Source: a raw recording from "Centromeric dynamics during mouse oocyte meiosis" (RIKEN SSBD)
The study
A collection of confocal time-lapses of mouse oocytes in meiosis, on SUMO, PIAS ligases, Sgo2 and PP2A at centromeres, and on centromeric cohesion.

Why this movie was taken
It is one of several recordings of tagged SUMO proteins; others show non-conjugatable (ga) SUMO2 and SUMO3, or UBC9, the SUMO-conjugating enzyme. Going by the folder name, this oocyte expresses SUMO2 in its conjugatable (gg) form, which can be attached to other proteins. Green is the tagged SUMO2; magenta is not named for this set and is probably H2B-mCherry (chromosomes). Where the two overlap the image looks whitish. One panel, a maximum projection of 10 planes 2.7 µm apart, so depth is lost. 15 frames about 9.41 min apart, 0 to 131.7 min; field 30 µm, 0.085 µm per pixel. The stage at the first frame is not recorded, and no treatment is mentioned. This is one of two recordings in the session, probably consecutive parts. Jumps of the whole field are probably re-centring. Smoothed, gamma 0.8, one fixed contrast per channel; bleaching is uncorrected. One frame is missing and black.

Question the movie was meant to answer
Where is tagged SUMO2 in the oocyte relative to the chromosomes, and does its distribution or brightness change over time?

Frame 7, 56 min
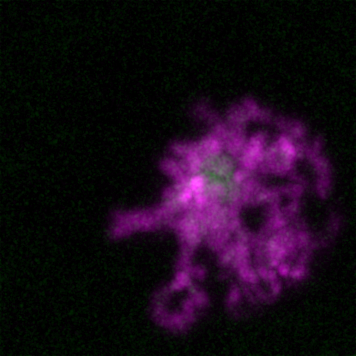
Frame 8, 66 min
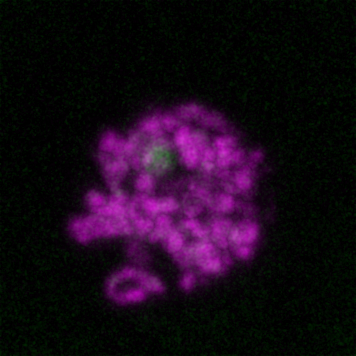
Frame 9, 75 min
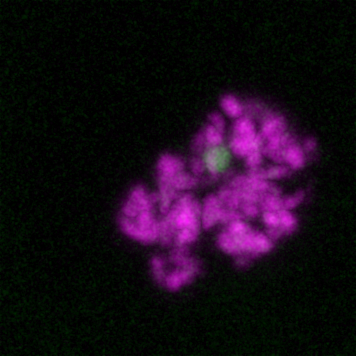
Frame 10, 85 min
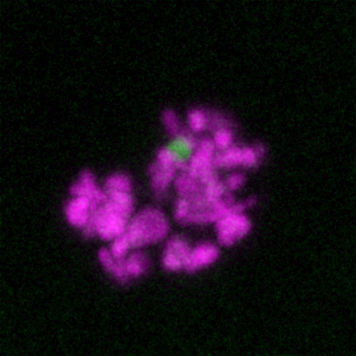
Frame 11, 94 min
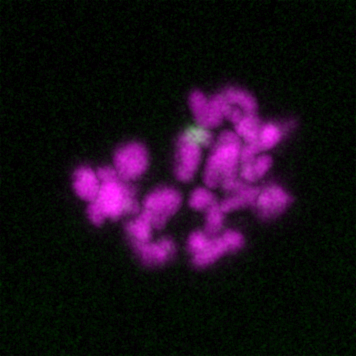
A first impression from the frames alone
One compact SUMO2 body outlives nuclear breakdown and keeps its peak brightness as it shrinks. Frames: after breakdown, a single rounded SUMO2 body stays near the chromosomes for over an hour. It narrows from about 2.1 to 1.05 µm (66-132 min). Its peak rises to 85 min and then holds, while its summed signal is roughly steady to 103 min and about a quarter lower by 122 min. Cytoplasmic SUMO2 is near background throughout. Knowledge: most nuclear bodies dissolve at M-phase entry. Inference: SUMO2 first packs into a denser body, then material leaves from the edge at near-constant density, as a condensate or ageing aggregate would behave. A second SUMO2 oocyte in the set shows one shrinking body and the non-conjugatable SUMO3 oocytes keep none, which suggests that conjugation helps maintain it.

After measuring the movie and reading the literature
SUMO2 body shrinks, possibly a nucleolus remnant
In two of two mouse egg cells, one round body carrying tagged SUMO2 stays among the chromosomes after the nucleus breaks down and shrinks for over an hour without dimming much; its place suggests, but does not prove, that it is the last piece of the dissolving nucleolus.

What cannot be tested comes first. These movies have no nucleolar marker, no SUMO2ga oocyte filmed through breakdown, no matched expression and planes 2.7 µm apart. Origin, mechanism and the role of conjugation are therefore inferences.

What is seen is solid. In 2 of 2 oocytes expressing conjugatable SUMO2, when the nucleus opens and SUMO2 disperses, one rounded body remains. In the main movie it narrows from 2.10 to 1.05 µm (66-132 min) while its amplitude rises and then holds. In L23 it narrows from 2.13 to 0.90 µm with no net dimming, though the peak fluctuates nearly twofold. Chromatin-bound SUMO2 fades about threefold or more meanwhile, so bleaching or scaling is not the cause. A rough index of material falls 4-13-fold, so it loses material throughout. In what appears to be the later recording of the main oocyte, the body shrinks on and is gone by 113 min; disappearance is thus seen in 1 oocyte.

'Outlives nuclear breakdown' is not shown for the bright interphase sphere, which cannot be distinguished at 47 min. The better reading is a nucleolar remnant. In L23, green fills a collapsed H2B-ringed nucleolus just after breakdown; the next frame has a small body of similar brightness in a chromatin-poor hole. In the main movie a ring gives way to a ~4 µm blob, then the body. A registration test run for this report places main's nucleolar centre 1.6 µm from the blob (4% by chance), but L23's 2.9-3.1 µm away (12-14%), and it cannot exclude survival of the interphase sphere, which overlies the nucleolus. The chromatin hole is weak in main f8 and absent in L23 f8. I put nucleolar origin at 60%.

The claim that non-conjugatable oocytes keep none must be narrowed. Of two SUMO3ga oocytes, L8 shows green in both residual nucleoli, then no body; L5 has a body whose amplitude falls 50, 35, 10 over 19 min. One SUMO2ga oocyte has no matching body later, but its breakdown was not filmed. Two against two, with different paralogues, does not establish conjugation as the cause.

The projection cannot create a body that narrows in two oocytes, but it prevents true volumes, hides depth and could cause some peak scatter; smoothing limits the last widths.

The nearest opened paper, PMC9194678, reports SUMO in oocyte nucleoli; PMC11503394 says the surrounded nucleolus lingers after breakdown. What is left as new is the live course of the SUMO2 body. The source paper was unreadable. A nucleolar marker filmed with SUMO2gg and SUMO2ga at matched levels would decide.

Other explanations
1. The pre-breakdown SUMO-rich sphere or focus survives and shrinks: ~22%. For: in main the f5 sphere maps within 1.4 µm of the f6 ring centre, so position cannot exclude it, and bright f6 nucleoplasm could hide it. Against: contrast drops from 70 to 24 at f6 with no matching blob; L23's brightest interphase body lay outside the nucleolar ring and no equal body is there at f6.
2. New condensate or aggregate of overexpressed tagged SUMO2: ~15%. For: exogenous protein, roughly held peak, L23's jump in size. Against: it shrinks and, in one oocyte, disappears.
3. Focus or projection: ~3%; two oocytes narrow monotonically and one continues in another recording. Planes 2.7 µm apart can account for part of the amplitude scatter.
4. For the gg/ga contrast only: SUMO3 versus SUMO2, or expression level: ~50-60%. SUMO2ga L4 shows no spot above its noise in 7 of 8 frames read out, where gg L20 starts at 21 SD, but L4's earlier history was not filmed, the oocyte may be older, and its background is higher (46 versus 20).

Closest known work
Nearest opened: PMC9194678 (beginning and keyword passages). SUMO with PML clients in the nucleolus and pericentromeric heterochromatin of maturing mouse oocytes; SUMO around chromosomes after resumption. Same: nucleolar SUMO in oocytes. Differs: fixed cells; no remnant followed through breakdown in the passages read.
PMC11503394 (keyword passages): the surrounded nucleolus disintegrates gradually at breakdown but stays recognisable for some time in the mouse. Same: lingering remnant. Differs: no SUMO, no size course.
PMC11496499 (keyword passages): endogenous SUMO-2/3 nuclear, then on chromatin after breakdown; no separate body mentioned there, which gives no support for an endogenous counterpart.
PMC8082495 (keyword passages): fibrillarin-GFP in oocyte nucleoli; the remnant's fate is not covered there.
PMC4616058 (abstract only): SENP3 in oocytes.
Left as new: the live size and brightness course of one SUMO2 body in 2 of 2 oocytes, and its shorter life in ga.

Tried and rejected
- Same body as the interphase sphere: no matching blob at f6, but registration could not exclude it.
- Saturation, bleaching: no saturated green pixels f7-f15; chromatin green fades while body peak does not.
- Bleed-through of H2B: late ga chromatin green 3.7-4.8 against background 2.8-3.9, so negligible.
- H2B hole as a general mark: present in L23 f7 and L5 f5-f7, weak in main f8, absent in L23 f8.
- Registration as proof of origin: 4% in main but 12-14% in L23.
- 'ga keeps none': narrowed; L5 has a body for three frames, amplitude 50, 35, 10; f8 is black and nothing is found from f9. Its f5 width depends on the fit window (2.68 or 3.55 µm).
- Automatic fits picked other specks in L23 f7, L20 '_1' f8 and after f15; L23 f7 was refitted and the L20 track checked by eye.
- Ten searches found no report of this remnant; they cover open titles and abstracts only.

